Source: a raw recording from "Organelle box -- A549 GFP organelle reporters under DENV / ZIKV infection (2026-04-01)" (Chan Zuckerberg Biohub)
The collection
Live A549 human lung adenocarcinoma cells, each well carrying one GFP-tagged organelle marker, were imaged in 3D every 6 h on a spinning-disk confocal in uninfected, Dengue-virus and Zika-virus wells, two replicate wells each. With this marker there are 18 Dengue, 17 Zika and 18 uninfected fields. Fields of one well may overlap and are not independent replicates.
This movie: one field of Dengue well A3; nobody chose it for what it shows, so it may be uneventful. Left: GFP-SEC61B, a marker for endoplasmic reticulum, as a maximum projection that may not span the cells' whole depth, reduced in size, gamma 0.7, fixed contrast; the brightest parts can saturate. Right: label-free phase, one plane, reconstructed from brightfield. Scale 0.352 µm per pixel. Four frames, at 0, 6, 12 and 18 h after the first; filming began a few hours after virus was added, exact delay and dose not given. No channel reports which cells are infected. Cells can move, divide or detach unseen between frames. No correction for bleaching, drift or focus was added. Machine-predicted nucleus and membrane channels are not shown.

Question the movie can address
Do the distribution and brightness of the endoplasmic reticulum marker, and the cells' shape and number, change over 18 h in a Dengue-virus well, and how does this compare with uninfected and Zika-virus wells?

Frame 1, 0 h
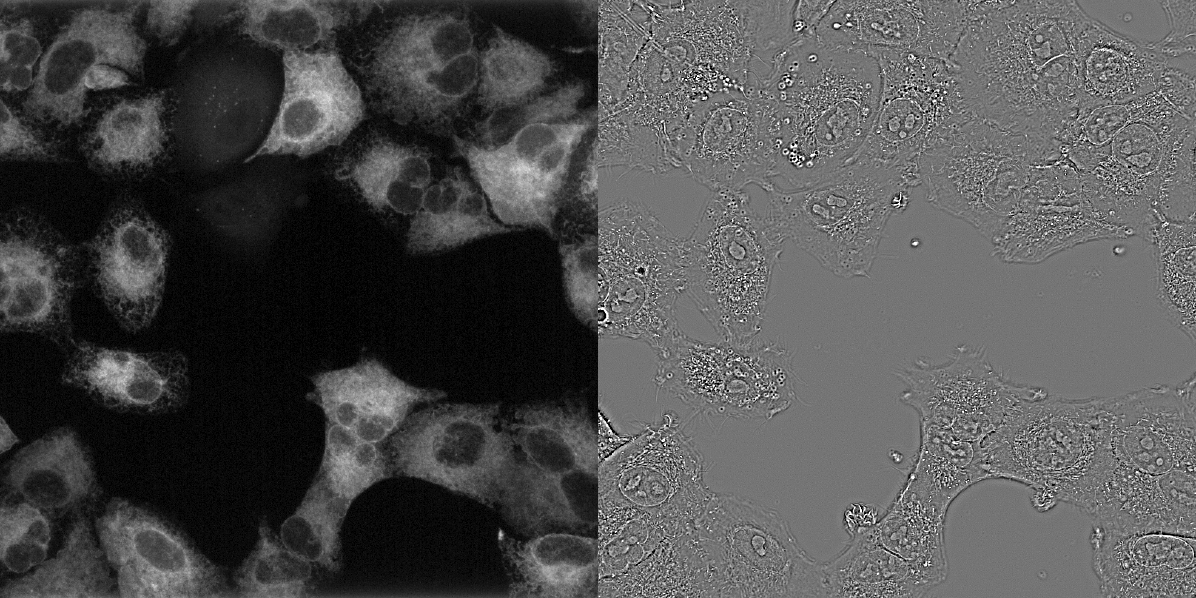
These A549 lung epithelial cells carry GFP on SEC61B, a subunit of the Sec61 channel that passes newly made proteins into or across the ER membrane. The marker therefore traces the ER from the nuclear envelope, which is continuous with it, through dense perinuclear membrane to peripheral tubules. Dengue virus depends on this organelle: in other work, its polyprotein is made and inserted at the ER, and viral proteins bend the membrane into replication compartments. The experiment asks whether that remodelling changes ER layout, or costs cells their shape or survival.

At this first time point, a few hours after virus addition, the ER looks largely intact. SEC61B rims the nuclei, fills the central cytoplasm and thins into a lacy network at several cell margins. Most cells are flat and spread in islands separated by bare substrate, with nucleoli visible in phase. Two neighbouring cells carry very little marker although phase shows them well spread, so they probably express little GFP-SEC61B rather than lacking ER. Several cells have lobed or multiple nuclear compartments, probably pre-existing division errors. One small cell has especially bright perinuclear ER, but its thickness or expression could explain that; no cell can be called infected.

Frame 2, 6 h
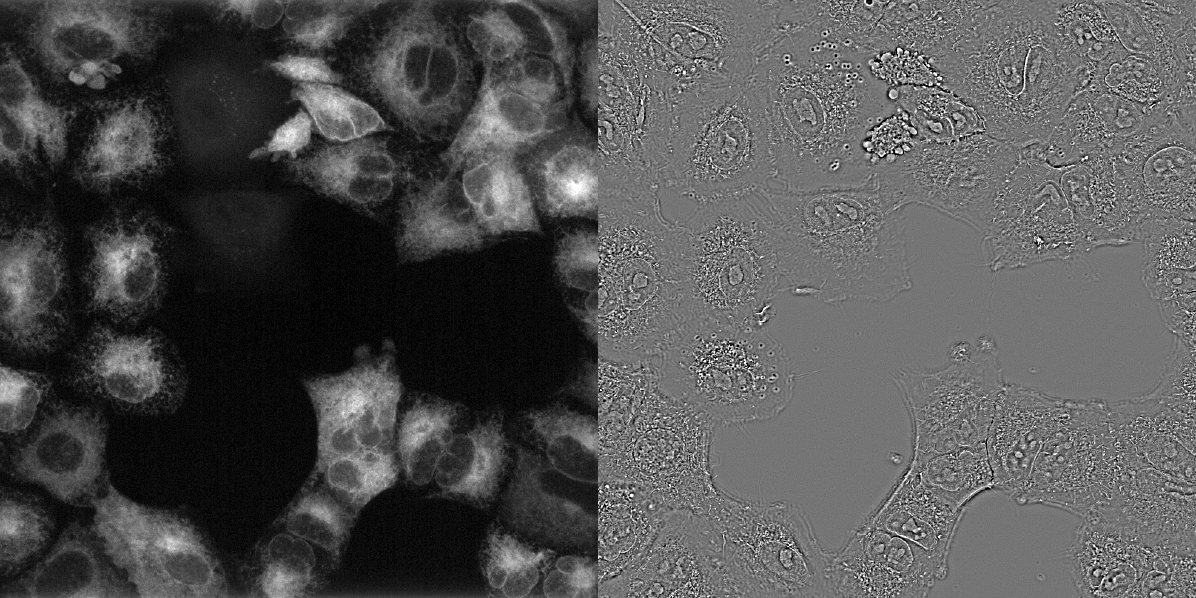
Over these 6 h the ER in several cells has gathered into a dense patch beside the nucleus. SEC61B, fairly even in most cells at 0 h, now forms a bright one-sided patch in cells along the left side and at the right edge, while lacy tubules persist around it. In other work, flaviviruses including dengue concentrate ER membrane near the nucleus as replication compartments build up (PMC10754076), so early infection is a plausible cause. Uninfected fields, however, show similar broad one-sided ER at this time, and the brightest patches take up only slightly more of the marker-bearing area here (about 2%, against about 1%). The shift is therefore too small to separate infection from normal ER positioning or cell thickness.

Most cells stay attached and spread, and bare substrate falls from about 29% to 22% of the field. Where one bright cell lay beside the low-marker pair, two small, heavily blebbing bodies now flank a compact cell with a two-part nucleus. Neither body shows a nuclear rim; they may be dying or blebbing after division, and their origin was missed between frames. Blebbing is probably not new here, because a smaller bright, granular body beside another nucleus was present at 0 h and is now lobulated. The low-marker pair stays dim yet healthy, supporting low expression.

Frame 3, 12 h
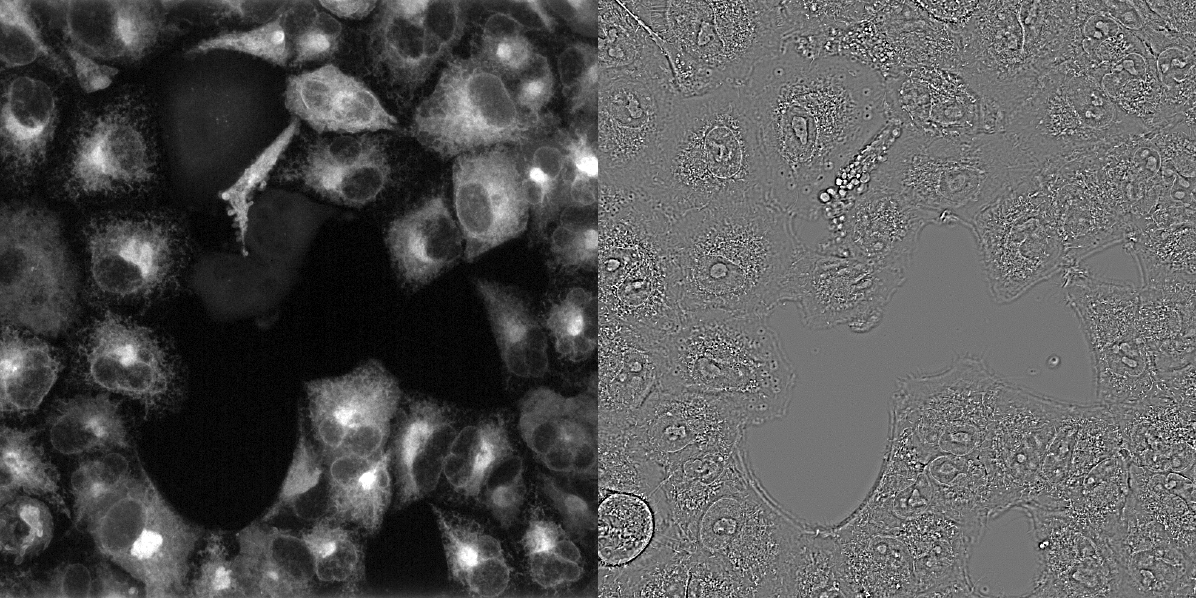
The ER is now condensing into compact masses beside the nucleus in many cells. The broad SEC61B patches of 6 h have given way to tighter, much brighter foci, some saturated, most strikingly along the right side and bottom; several sit in a nuclear notch or between nuclear lobes. Lacy peripheral tubules persist and the typical marker level across the cells is unchanged, so membrane is being concentrated locally rather than the whole network collapsing or the marker rising everywhere. Bright foci cover nearly 4% of the marker-bearing area, while uninfected fields at this time stay below 1% and show no comparable masses; a field from the second dengue well condenses too. This fits dengue replication membranes far better than the 6 h patches did, although stress-driven ER clustering in infected wells could contribute. Other cells keep diffuse ER, so the response is uneven.

The cells remain mostly spread and have narrowed the bare gaps to about 13% of the field. The lower low-marker cell, which had one nucleus with two nucleoli, is now apparently two dim cells, suggesting division. Two bright, narrow bodies lie near the place of the 6 h blebbing pair, one still beaded with blebs; if they are the same, neither died quickly. One cell at the lower left has rounded up, either for mitosis or in dying, with bright, convoluted ER inside it.

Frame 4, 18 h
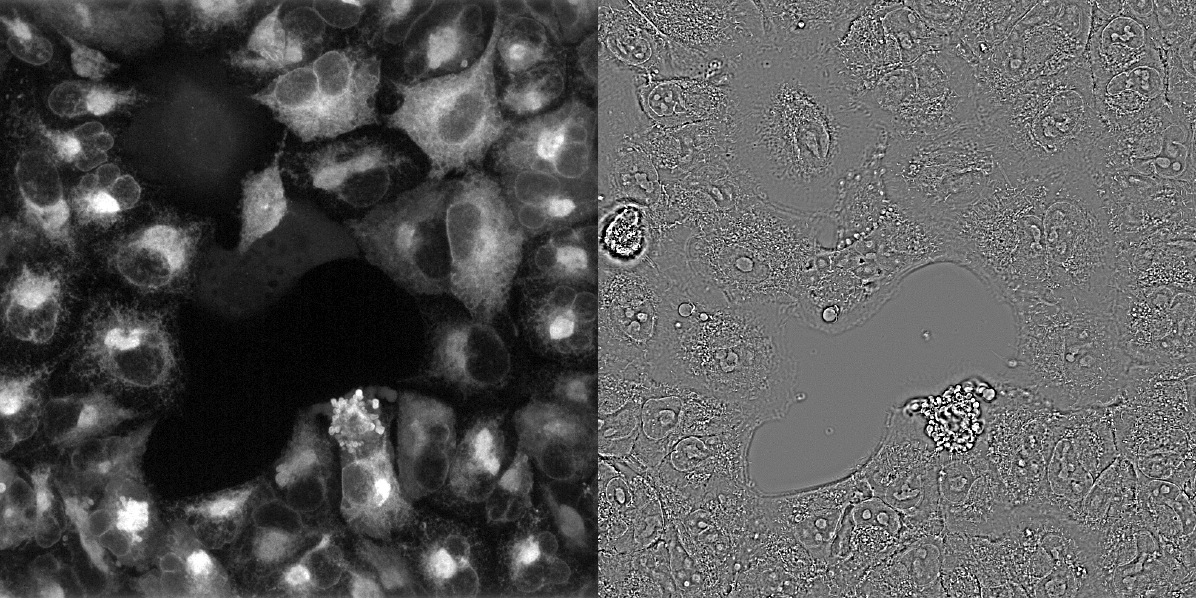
The ER is now held as a compact mass beside the nucleus in many cells, including more along the left side. SEC61B masses sit in nuclear notches or against lobes. In three of four cells that can probably be followed from 12 h they have grown larger, one from about 35 to 65 µm² at a fixed brightness, though saturation hides any rise in density. Fine tubules and nuclear rims persist, so the network is reorganised rather than lost. Uninfected fields fill their gaps over the same hours without forming such masses, so time and crowding do not explain them. Dengue replication membranes are the likeliest cause, but no channel shows virus in these cells. Two neighbouring cells with multilobed nuclei, not recognisable at 12 h, may be daughters of an abnormal division; lobed nuclei also occur in uninfected wells.

One cell at the gap's edge has shrunk and is blebbing heavily, with bright ER in its blebs, so it is probably dying. It appears to be the upper of two stacked cells, each of which held an ER mass at 12 h; the lower one keeps its mass and its shape. Most cells stay spread and have narrowed the gap to about 8% of the field, so death is sporadic and its link to infection unknown. A rounded, refractile body has appeared at the left edge without matching marker signal, probably a cell lifted above the sheet or its remains. The bright body among the low-marker cells is now a broader diamond, still edged with beads and showing no clear nucleus. The rounded cell at lower left is gone, its fate unseen.

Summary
SEC61B marks the ER, where cells make secretory and membrane proteins and where, in other work, dengue virus builds its replication compartments. At 0 h, most A549 cells had ER around the nucleus, grading into lacy peripheral tubules. By 6 h, the ER in several cells had gathered into one-sided patches, much as in uninfected cells. By 12 h, many cells held tighter, brighter masses beside the nucleus, and by 18 h such masses were common across the field. Nuclear rims and tubules persisted, so ER was concentrated locally while the network survived. Some cells kept diffuse ER, so the response was uneven.

Most cells stayed attached and spread, and bare substrate shrank from about 29% to 8% of the field. One low-marker cell had apparently divided by 12 h. Blebbing bodies were sporadic, and a gap-edge cell that apparently held an ER mass at 12 h was shrunken and blebbing at 18 h. The masses are associated with the dengue wells and fit dengue-driven ER remodelling, but no channel shows which cells were infected.

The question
Largely answered for ER distribution, at the level of the fields compared. Bright ER foci (one fixed brightness, at least 5 µm²) rose from 0.6% to 2.0, 3.9 and 4.4% of the marker-bearing area. A field from the second dengue well rose from 0.2% to 2.6%. Two uninfected fields, one per well, showed no such rise: they started at 0.7–0.8% and ended at 0.1–0.4%, with no compact masses, although they closed their gaps just as much. Time and crowding alone therefore do not produce the masses. Two Zika fields, one per well, stayed much lower (0.2 and 1.2% at 18 h): a few cells had a compact mass, and others held scattered bright ER beads. Condensation was thus commoner in the dengue wells but not exclusive to them; dose, timing or infection rate could explain the difference.

Typical marker brightness within cells stayed level, so the change is mainly redistribution, though saturation and a projection of limited depth leave total marker per cell uncertain. Cell shape changed little overall, apart from gap-edge spreading, a rounded cell at 12 h and isolated blebbing. Cells cover more of the field by 18 h, but division and migration cannot be separated at 6 h intervals, and I made no cell count. With two wells per condition and one field from each, this is a consistent association and not proof of cause.

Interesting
1. ER masses often sit in nuclear notches or between lobes (12 and 18 h). They may gather at the centrosome and indent the nucleus, or occupy existing notches; lobed nuclei were already present at 0 h and also occur in uninfected wells. The association is fairly clear, its cause unknown. In other work, Zika compartments moved and merged even under nocodazole (PMC10754076), whereas another study found microtubules organised at the Zika viroplasm's core (PMC8699624). Staining for dsRNA, NS3 and pericentrin, with nocodazole treatment and uninfected controls, would show which applies here.

2. The upper low-marker cell contains many refractile droplets or vacuoles in phase at 0 and 6 h, but few at 12 and 18 h. If these are lipid droplets, it may be consuming them, as dengue-induced lipophagy does in other work (PMC3185800). Confidence is low: this is one cell in one focal plane. Live lipid and endosome dyes, with an autophagy inhibitor, would test this.

3. Bright blebbing bodies at 6 h are followed by narrow bodies at 12 h and a broader, still beaded diamond at 18 h. This could be partial recovery from blebbing, slow death, or replacement by another cell; identity is uncertain. Imaging every 10 minutes with a caspase reporter and a DNA dye would decide.

